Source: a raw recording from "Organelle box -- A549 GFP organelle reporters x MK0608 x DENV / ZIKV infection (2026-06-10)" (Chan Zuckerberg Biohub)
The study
Live human lung adenocarcinoma cells (A549), each well carrying one GFP organelle marker and one mCherry virus reporter, are filmed with or without dengue or Zika virus, and with the antiviral MK-0608 (blocks viral genome replication) or its solvent DMSO.

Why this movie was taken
It is one of 9 fields of well 08, the uninfected, DMSO-only control, to set beside uninfected cells with MK-0608 and dengue-infected wells with either treatment. Fields of one well may overlap. Top left: GFP-TOMM20 (mitochondrial outer membrane), maximum projection that may not span the whole cell depth. Top right: label-free phase, one plane. Bottom left: mCherry pAL40, dengue infection sensor; from general knowledge, not the record, such sensors sit in the endoplasmic reticulum and enter the nucleus once viral protease cuts them. Bottom right: merge, GFP green, mCherry magenta. Spinning-disk confocal, 0.352 µm per pixel. Only 4 frames, at 0, 6, 12 and 18 h after the first; cells can move, divide or detach unseen between them. Fixed contrast, gamma 0.7; brightest parts can saturate. No bleaching, drift or focus correction. It was not chosen for what it shows and may be uneventful.

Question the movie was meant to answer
Without virus or antiviral, what do the mitochondria, cell appearance and sensor signal look like over 18 h, and does anything change?

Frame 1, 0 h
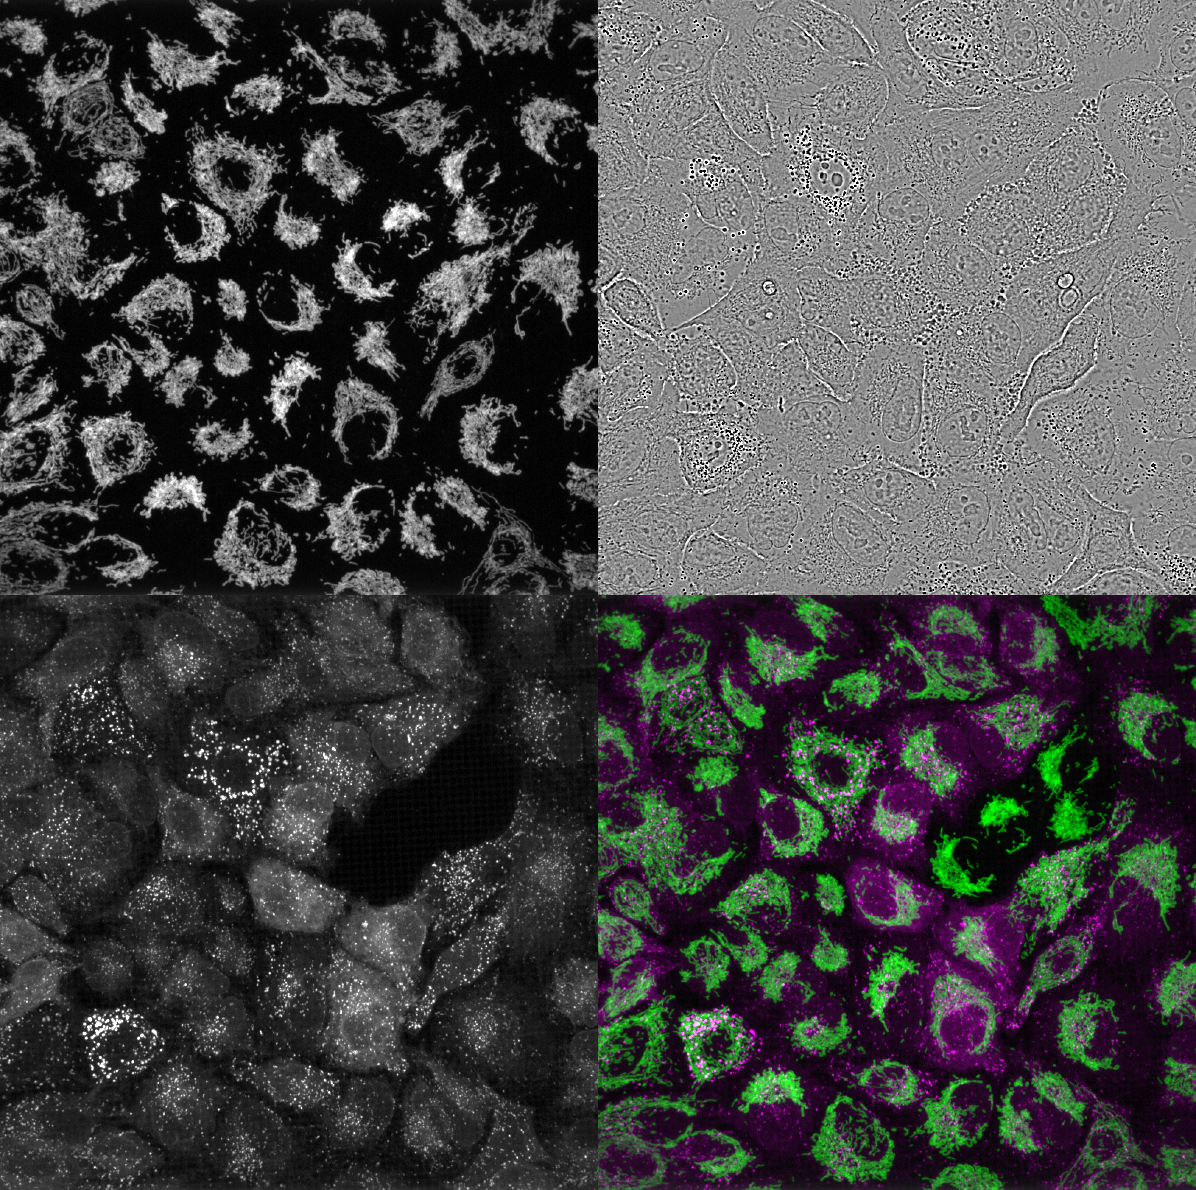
These A549 cells form a nearly confluent, flat epithelial sheet, and this well shows how they behave without virus or drug. GFP-TOMM20 sits in the mitochondrial outer membrane, where the native protein acts as an import receptor, so it outlines a network that constantly fuses, divides and travels along microtubules. The mCherry sensor should stay outside the nucleus until dengue protease cuts it, as in a related ER-anchored reporter [PMC12336820]; with no protease here, any nuclear signal or later drift is baseline.

At 0 h the sheet looks healthy: phase shows spread cells with clear nuclei and nucleoli, and one spindle-shaped cell among them. Two round bodies about 6 µm wide, too small to be whole rounded cells, lie on or inside a spread cell and may be debris or engulfed fragments. Most mitochondria are tubular and packed into rings or one-sided crescents around the nucleus, probably near the microtubule-organizing centre, with short pieces scattered outward.

Sensor level varies widely. Four adjoining cells have mitochondria but almost no mCherry, so they probably lost or silenced the reporter and could not report infection. Elsewhere a diffuse signal rims many nuclei, as an ER protein would, and over most nuclei it is about as bright as over the cytoplasm. It is joined by puncta, possibly lysosomal because mCherry tends to persist there [PMC3931630]. The two cells with the brightest puncta are also full of phase-dense granules, but puncta and granules do not match point for point, and granules also line the sensor-poor cells; they are probably different compartments.

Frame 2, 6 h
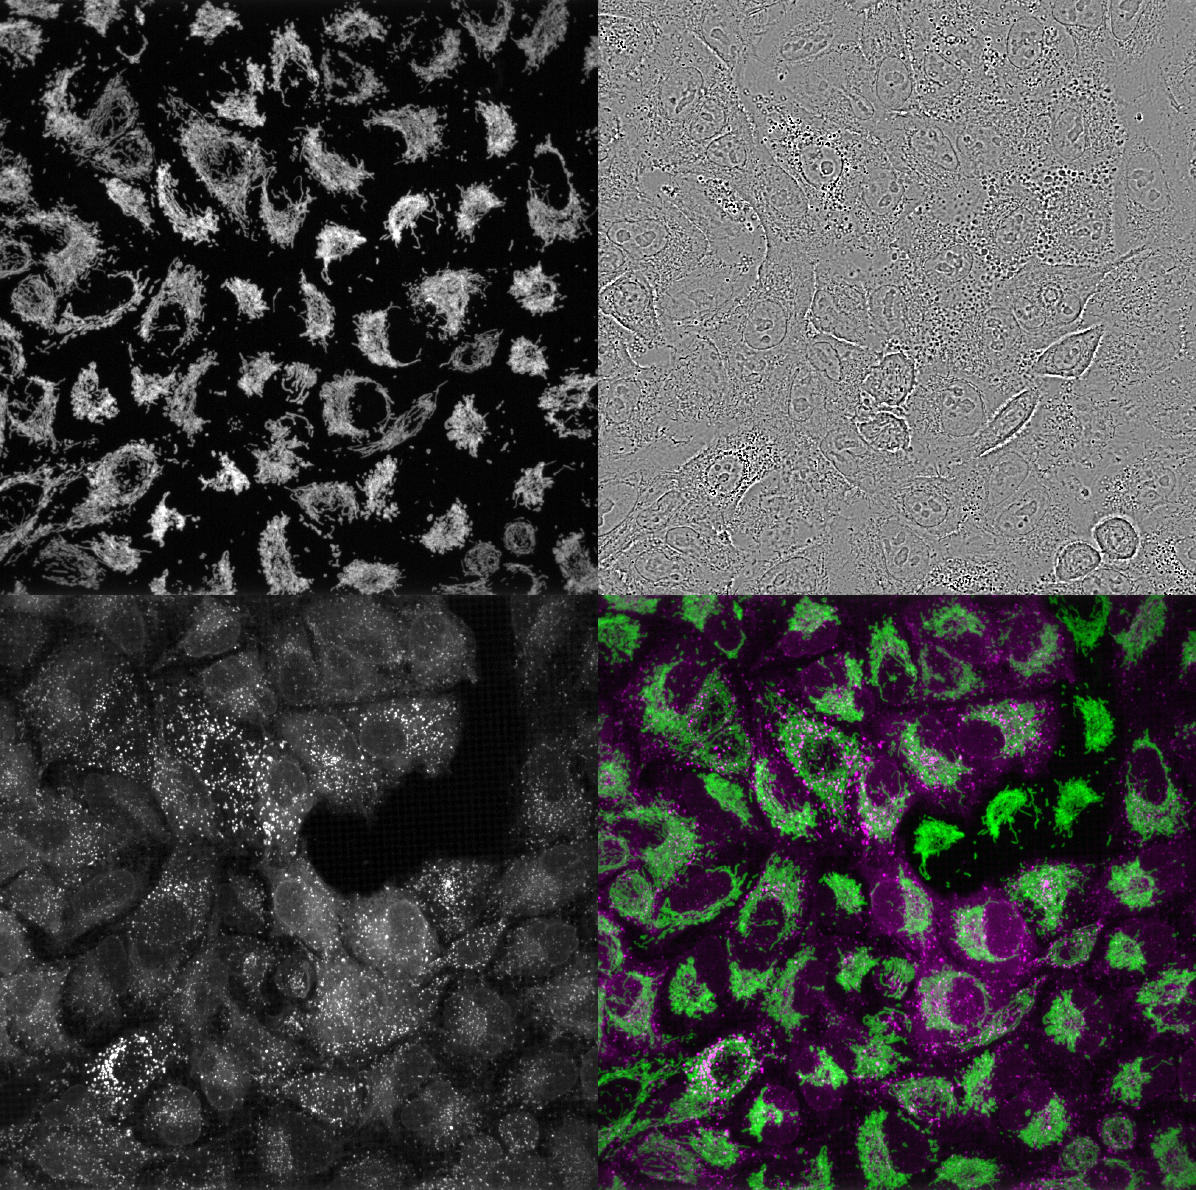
The sheet keeps renewing itself, and its mitochondria stay mostly tubular and perinuclear, with no widespread fragmentation or swelling. Where one spread cell had dim, thin mitochondria near the edge of the field, two small rounded cells now sit side by side with similarly dim networks, probably new daughters still flattening out. The spindle-shaped cell now has a similar neighbour, and another contracted pair lies nearby; division is likely but unseen, and migration or partial detachment could also explain these.

The sensor-poor patch persists with four cells rearranged inside it, supporting stable reporter loss rather than slow expression. The phase-dense granules that lined these cells have become about 1.7 times as dense there while staying steady in the rest of the sheet, still without mCherry puncta; some may be lipid droplets. In the cell with the brightest, most compact puncta, they have gathered into a crescent beside the nucleus. Some bright cells still have diffuse signal over the nucleus, so without virus that appearance is not proof of cleavage.

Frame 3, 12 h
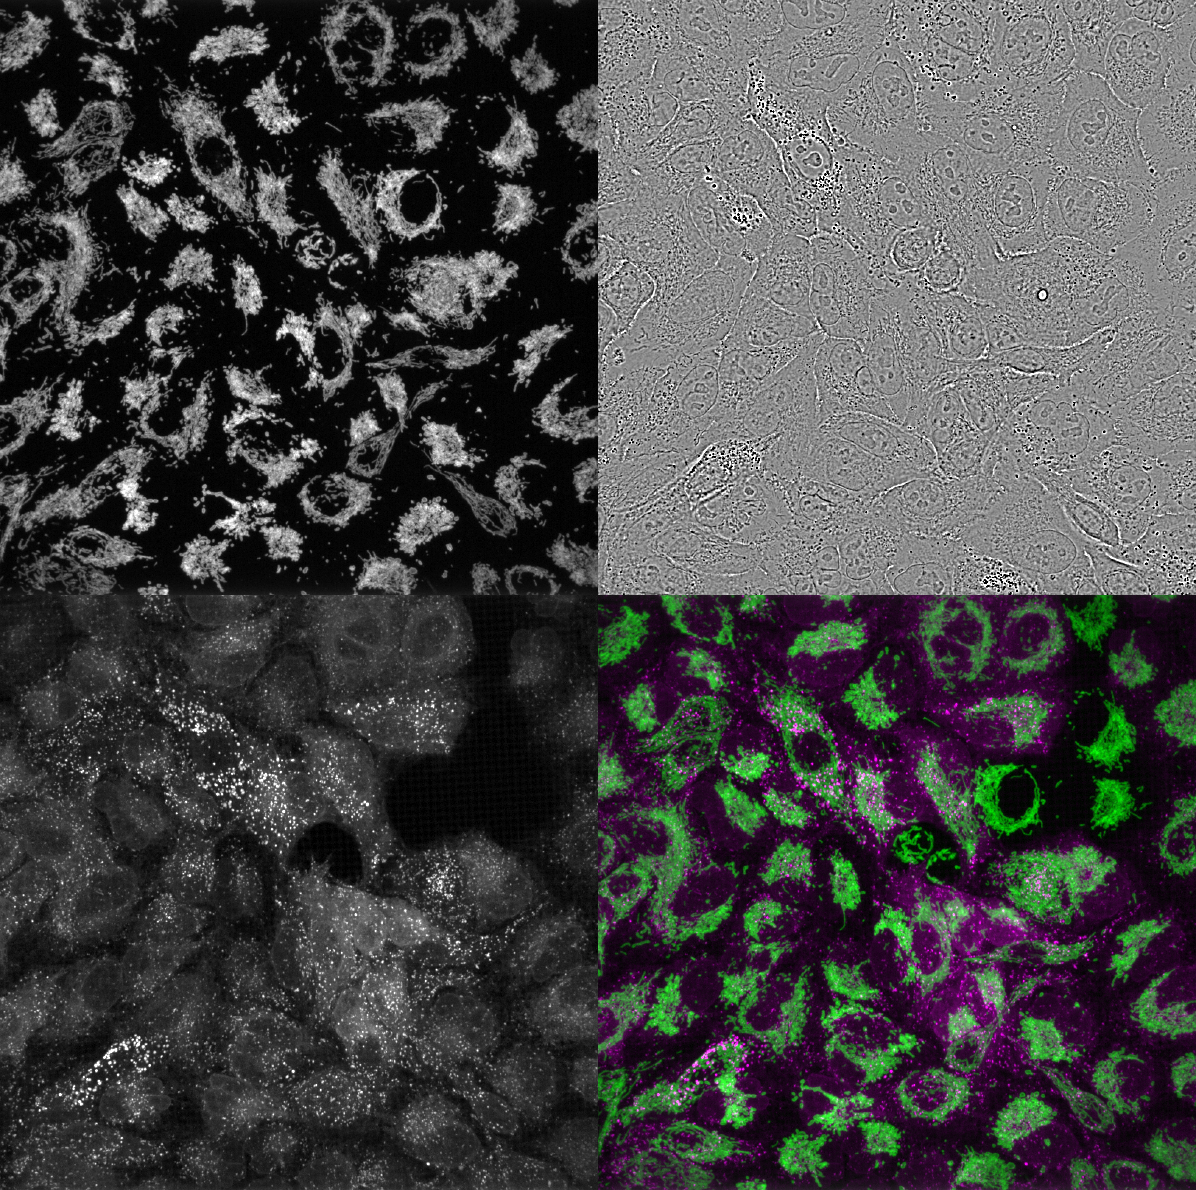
The sheet is still turning over without signs of widespread death. One sensor-poor cell has apparently been replaced by two small, rounded cells with sparse, curved mitochondria and equally little mCherry. If they are its daughters, both inherited the reporter loss; the division itself fell between frames. Sensor-positive cells now separate this pair from the rest of the patch, so neighbours have also migrated. The contracted pairs seen at 6 h are gone and spread or spindle-shaped cells occupy their places, which favours respreading over death, although individual identities are uncertain.

Several nuclei, outlined by the sensor in the surrounding ER, are now deeply lobed. Beside the cell with the brightest puncta, a nucleus that was only notched at 0 h has apparently divided into lobes around a compact cluster of mitochondria. Faulty mitotic exit or cytoskeletal pull on a soft envelope could cause this; with no virus present, infection cannot.

Mitochondria remain largely perinuclear and tubular. Several cells have short, rounded or ring-like ones, as a few did at 6 h, but the average network is no more broken up, so this may be ordinary fusion–fission variation or mild local stress.

Phase-dense granules in the patch have fallen to about a third of their 6 h density while changing little elsewhere, so a field-wide focus shift is an unlikely sole cause; cells may have consumed lipid droplets or carried them away. The sensor shows no sheet-wide shift into nuclei; the crescent of brightest puncta is now an elongated band.

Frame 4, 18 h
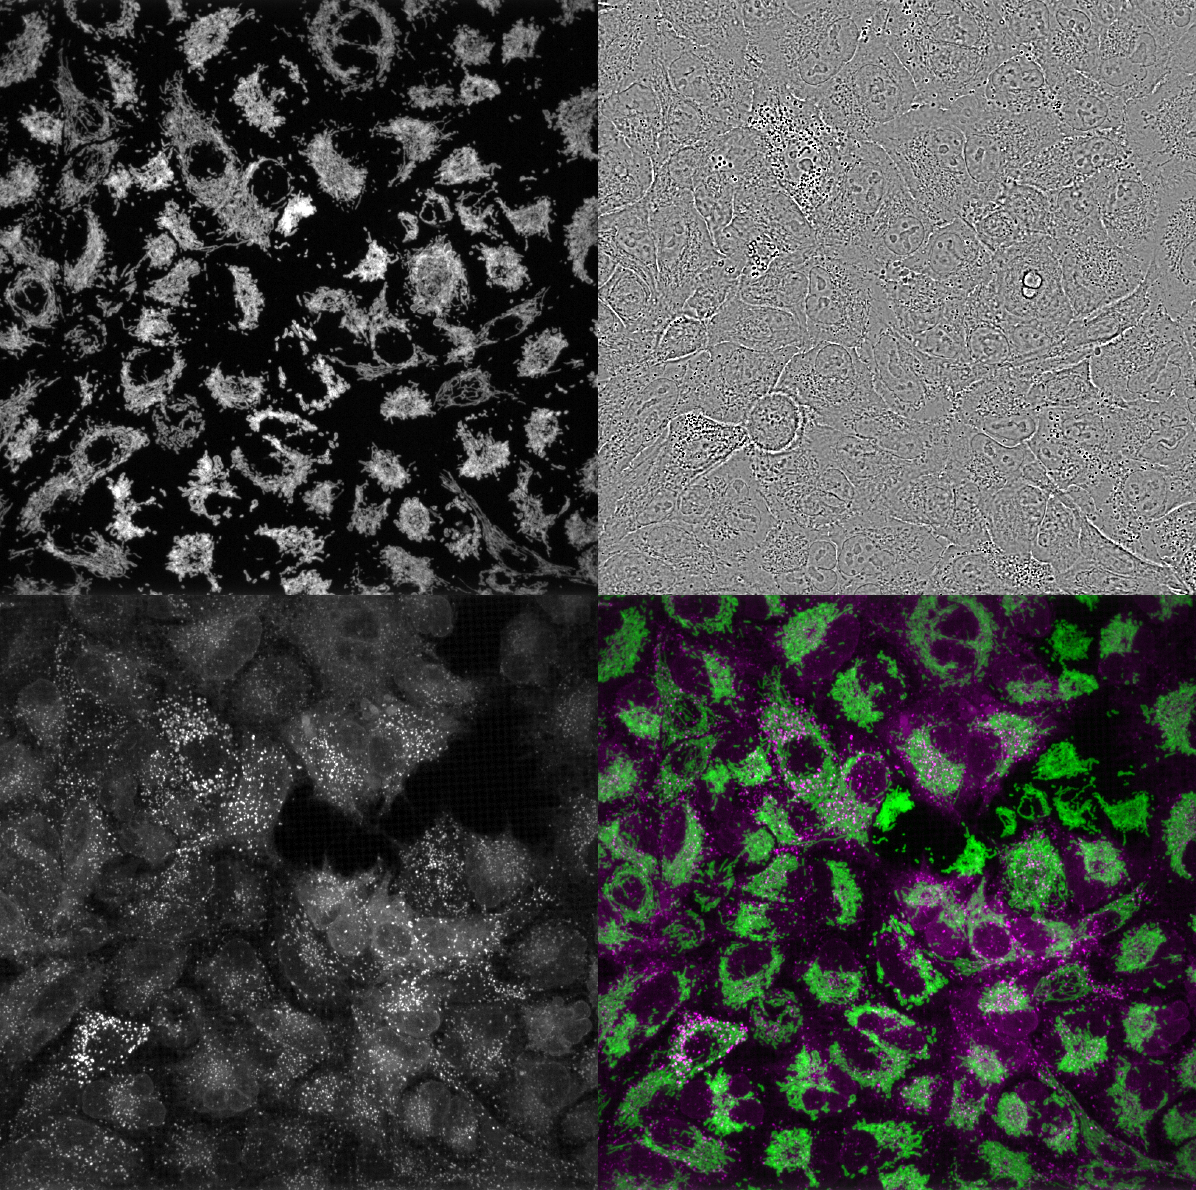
The sensor-poor cells appear to be proliferating: seven now stand where there were five at 12 h and four at 6 h. The small pair with sparse, curved mitochondria has probably become two spread cells with compact, bright TOMM20 networks, still almost without mCherry; that supports the earlier division reading and stable inheritance of reporter loss. In the main patch, the cell with a mitochondrial ring is gone, and a similar small pair with curved mitochondria lies close by, probably new daughters. Sparse, looped mitochondria may therefore be a brief post-division state in some cells, rather than stress; in other cells mitochondria fragment in mitosis and start to elongate again in telophase [PMC8595210].

Near the puncta-rich cell with the lobed neighbour, one cell has rounded to about 20 µm with a bright phase edge and a dim, dispersed mitochondrial network. It shows no nuclear outline, and the sensor is excluded from a central patch holding a clump of dark specks, perhaps chromosomes, so it is probably in mitosis, although without a DNA marker detachment remains possible. Lobed nuclei persist, including the one beside the puncta-rich cell, now with three clear lobes.

A few spread cells keep short, thick mitochondria, while most networks remain tubular and perinuclear. The sensor still shows no sheet-wide nuclear shift: most nuclei are about as bright as their surroundings or dimmer, whereas in a dengue-infected DMSO well at this time most nuclei are filled and far brighter. The brightest puncta are about a quarter fewer than at 0 h while diffuse signal is steady; turnover, bleaching or focus could explain that. Over 18 h, this control shows turnover and migration, not a collective mitochondrial or nuclear-sensor response.

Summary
In this uninfected, DMSO-only sheet, A549 cells migrated and apparently divided while keeping organized mitochondria. TOMM20 marked mostly tubular networks gathered around or beside nuclei at all four times; in cells generally, fusion, fission and microtubule transport maintain such networks.

At 0 h, the sheet was nearly confluent and a patch of four cells almost lacked the mCherry sensor. By 6 h, those cells had rearranged, and small rounded pairs elsewhere suggested recent division. By 12 h, a small sensor-poor pair lay apart from the main patch, with sensor-positive cells between, and several nuclei in the sheet were deeply lobed. By 18 h, two spread sensor-poor cells with bright TOMM20 stood near that pair's position, and another small pair had appeared in the main patch, making seven sensor-poor cells. A sensor-positive region also held a rounded, probably mitotic cell. No division was caught directly, and lineages are inferred.

Sensor-positive cells kept a steady diffuse signal, but the brightest puncta became about a quarter fewer, a decline also present in neighbouring fields of this well. The cell with the most compact bright puncta repeatedly redistributed them.

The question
The movie answers partly. All four frames show a largely intact sheet, mostly tubular perinuclear mitochondria and no sheet-wide movement of sensor into nuclei. Average mitochondrial shape hardly changed here or in two other fields of the well. Individual cells changed: pairs appeared at 6, 12 and 18 h, one cell rounded at 18 h, some cells had short or looped mitochondria, especially at 12 and 18 h, and some nuclei became lobed. Diffuse sensor signal over nuclei, mostly about equal to or below the surrounding cytoplasm, is part of this uninfected baseline; a dengue-infected DMSO field instead shows most nuclei brightly filled by 18 h. Sensor-poor cells could not report infection.

Six-hour gaps hide divisions, deaths and mitochondrial dynamics. Without a nuclear marker, weak nuclear signal cannot be separated from signal above or below. Without untreated wells, DMSO effects cannot be judged.

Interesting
1. Sensor-poor cells persist and appear to multiply, from four at 0 and 6 h to five at 12 h and seven at 18 h, suggesting heritable silencing or loss of the reporter. I am confident of the low signal, moderately of inheritance, since cells could also move in. Frequent imaging with lineage tracking, then sorting cells and measuring reporter DNA and mRNA, would separate silencing from loss.

2. Several small cells have sparse, curved mitochondria: one of the contracted pair at 6 h and the sensor-poor pairs at 12 and 18 h. This could be a brief post-division state before the network respreads, but rounding or stress could also explain it. My confidence is moderate to low. Imaging every few minutes with a DNA dye and a membrane-potential dye would test it.

3. One nucleus, notched at 0 h, has separate lobes around a mitochondrial cluster by 12 h and three clear lobes by 18 h, and other lobed nuclei appear. Lobed nuclei also occur in other uninfected fields, with and without MK-0608, so nuclear shape alone should not be read as infection. I am confident of the shape, less of its cause; a DNA or lamin marker with frequent imaging would separate faulty mitotic exit from deformation.

4. The two cells brightest in puncta at 0 h are rich in phase-dense granules, yet puncta and granules do not match point for point, and granules line the puncta-free sensor-poor patch at 0 h, crowd it at 6 h, fall to a third at 12 h and partly return at 18 h. They are probably different compartments, perhaps lysosomes and lipid droplets. Confidence in those identities is low; LysoTracker and a neutral-lipid dye would test them.

